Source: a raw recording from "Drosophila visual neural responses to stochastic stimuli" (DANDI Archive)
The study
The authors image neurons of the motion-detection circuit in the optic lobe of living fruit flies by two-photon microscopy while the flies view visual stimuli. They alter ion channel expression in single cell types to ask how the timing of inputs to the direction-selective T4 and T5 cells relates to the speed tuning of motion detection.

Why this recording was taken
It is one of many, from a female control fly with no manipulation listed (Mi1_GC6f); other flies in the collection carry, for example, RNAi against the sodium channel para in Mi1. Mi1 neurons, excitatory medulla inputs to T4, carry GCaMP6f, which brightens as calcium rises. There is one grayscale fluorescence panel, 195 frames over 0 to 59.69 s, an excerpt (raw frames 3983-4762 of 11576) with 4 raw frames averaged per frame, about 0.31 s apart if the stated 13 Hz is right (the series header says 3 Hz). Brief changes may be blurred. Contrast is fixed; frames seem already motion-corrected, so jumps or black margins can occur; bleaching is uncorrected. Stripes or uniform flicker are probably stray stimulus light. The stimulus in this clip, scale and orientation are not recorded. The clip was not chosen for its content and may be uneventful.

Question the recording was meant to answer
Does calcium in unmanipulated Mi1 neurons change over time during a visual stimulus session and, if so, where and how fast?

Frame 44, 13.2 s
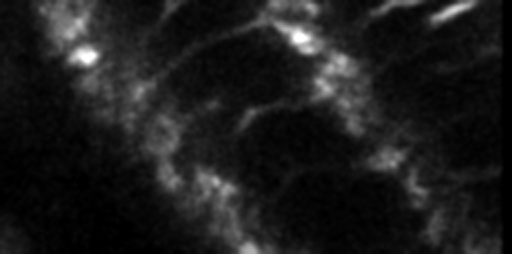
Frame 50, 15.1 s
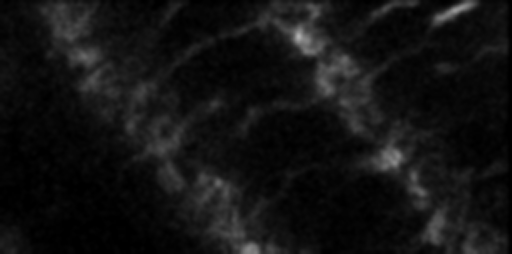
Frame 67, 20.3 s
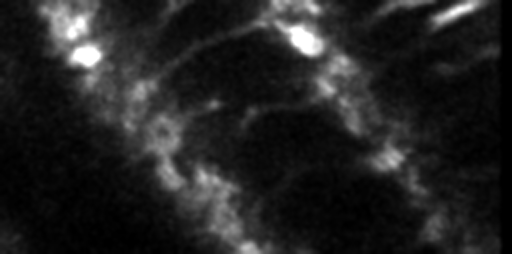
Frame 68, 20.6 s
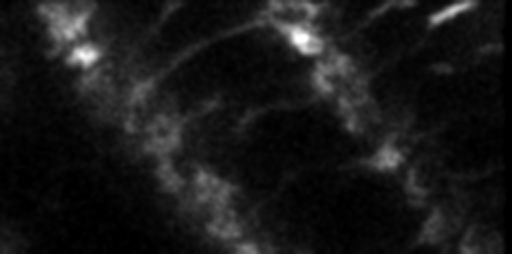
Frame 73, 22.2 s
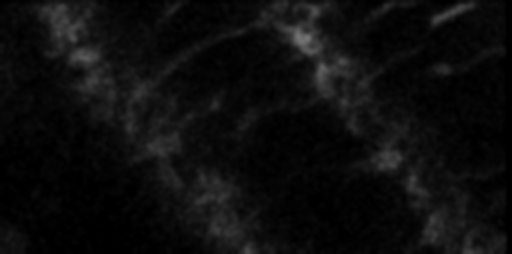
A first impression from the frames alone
One probable Mi1 column twice holds its calcium signal after its neighbours have dimmed. Seen: around 13.2-15.1 s and again from 30.5 s to about 35.7 s, the compact arbor stays bright while both spots and most arbors dim. A small first-layer far-end arbor and a thin interlayer neurite are also visible in these windows (small arbor clear at 13.2-15.1 and 32.3 s). The second episode is much larger. After 20.3 s the arbor falls with the rest, so slow decay is not fixed. Known: Mi1 arborizes in both M5 and M9/10, so linked arbors could be one cell. Inference: this column received longer drive, or its calcium clears more slowly after strong entry. The recurrence was not connected in the notes. A focus drift remains a real alternative because the neurite is already visible near 11.7 s without a bright arbor.

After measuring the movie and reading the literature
One fly visual column stays active for longer
In a fly brain viewing an unrecorded visual stimulus, one probable Mi1 column held a high calcium signal for about five seconds, once, slightly outlasting its neighbours; local episodes this large and long also occur in two of four other control recordings, so it is most likely an ordinary response to local visual drive, a cause that could not be tested here.

Three tests the explanation needs could not be run: aligning the trace to the stimulus in this column's receptive field, a calcium-insensitive reference for focus, and tracing one cell through a z-stack. The cause is therefore untested.

Mi1 cells are columnar, each looking at a small part of the visual field and arborising in an outer and an inner medulla layer (established knowledge). Differences between columns are expected when the stimulus varies across space.

What is seen: one compact arbor of 19 rose fourfold at 30.5 s and stayed high for about 5 s. Its excess over other arbors exceeds 3 SD for 18-20 frames whichever of five reference sets is used. The pixels clip at the peak, so its size is a lower limit.

Of the two episodes described, one survives. The 13-15 s episode is 2.3-3.2 SD for three frames, no larger than the contrast case at 20 s, and disappears with twelve reference arbors. In the confirmed event, neighbours rose too and stayed raised to 34.5 s; the arbor outlasted them by about 1.5 s.

The right neurite belongs with it. The best inner-layer match is a faint, cropped patch, not the bright arbor beside it, and glow does not explain the match. But the left neurite that should link them is at chance outside the episodes. One cell is inferred, not shown.

Local drive is favoured. Other columns here follow unrelated time courses, and one had its own 4.6 s episode just before. Under a loose rule, local sustained events occur in 4 of 4 other controls; at this event's size, in 2 of 4. The para-RNAi fly shows 0 of 14, but barely responds.

Against this reading: final decay is slower than in most other arbors, baseline is lower afterwards (0.172 to 0.130), and the adjacent hook and E region changes shape somewhat (0.934-0.941 against a median of 0.976). Some slow clearance or a local tilt thus remains possible, though shape elsewhere is unchanged.

Could processing have made it? This is one average-intensity plane. Averaging four raw frames blurs about 0.3 s, so it could alter the one-frame lag at 13-15 s but not create a 5 s plateau. The single plane could mix cells or hide tilt. The excerpt is 780 of 11576 raw frames, so recurrence is unknown, and the event was picked by eye as the largest.

The nearest paper opened, PMC13211874, already shows the Mi1 GCaMP6f plateau in sustained light. The source paper is unread. What remains is one outer arbor outlasting its putative inner partner once: a lead only.

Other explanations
1. Slow calcium clearance after strong entry: about 10%. For: final tau 1.18 +/- 0.15 s against 0.28 +/- 0.27 s at 20.3 s, and slower than L1end 0.71, L2b 0.89, L2c 0.80 in the same window. Against: spotL2 is 1.57 +/- 0.38 s then; the trace is a 4-5 s plateau, then falls from 2.3 to 0.5 in 1.2 s. It may add to the last second.

2. Local axial drift or tilt: about 10%. For: no red reference; baseline shifted afterwards; shape similarity of the adjacent hook and E region falls to 0.934-0.941 in the event (other blocks median 0.976, minimum 0.926; artificial blur 0.917), which their own activity could also cause. Against: upper second layer 0.985-0.988 and first layer 0.952-0.965, no loss; no tied lateral jump; second-scale onset shared with the general response.

3. Internally generated or feedback-gated activity: about 10%; untestable here.

4. Two overlapping cells within C: about 5%. C and patch change rank (C 1.6, patch 2.7 at 14.5 s; C 4.1, patch 3.4 at 31 s).

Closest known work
PMC13211874 (opened, passages read): nearest. Mi1 GCaMP6f responds to full-field light with a transient, then a sustained plateau that ends at light-off; its receptive field was mapped with 5-degree noise bars; silencing C2 enlarges and prolongs the response. Same: cell, indicator, plateau. Different: known stimulus, averaged axon terminals. Left over: one column in one trial, and outer against inner arbor; neither established as new biology.

PMC6823504 (opened, passages read): Mi1 at about 13 Hz under full-field stochastic stimulus. Same: cell and rate. Different: ArcLight and iGluSnFR, temporal filters.

PMC6079023 (not opened, abstract): Mi1 calcium in layers 8-10 under L1 activation. Same: layer-resolved Mi1 calcium. Different: optogenetic.

PMC9474608 (source): not openable.

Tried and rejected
Two equivalent episodes: the first depends on the reference arbors chosen and vanishes with twelve. Slow decay as main cause: plateau then fall, though some contribution remains. The small bright arbor as partner: weaker than the patch. Glow from C or bleed from the bright arbor as cause of the patch match: not supported. Para RNAi as a test: not comparable. 'All controls show events like this': narrowed to 2 of 4 at this event's size. Searches on adaptation, receptive fields and compartment signals gave no closer match.

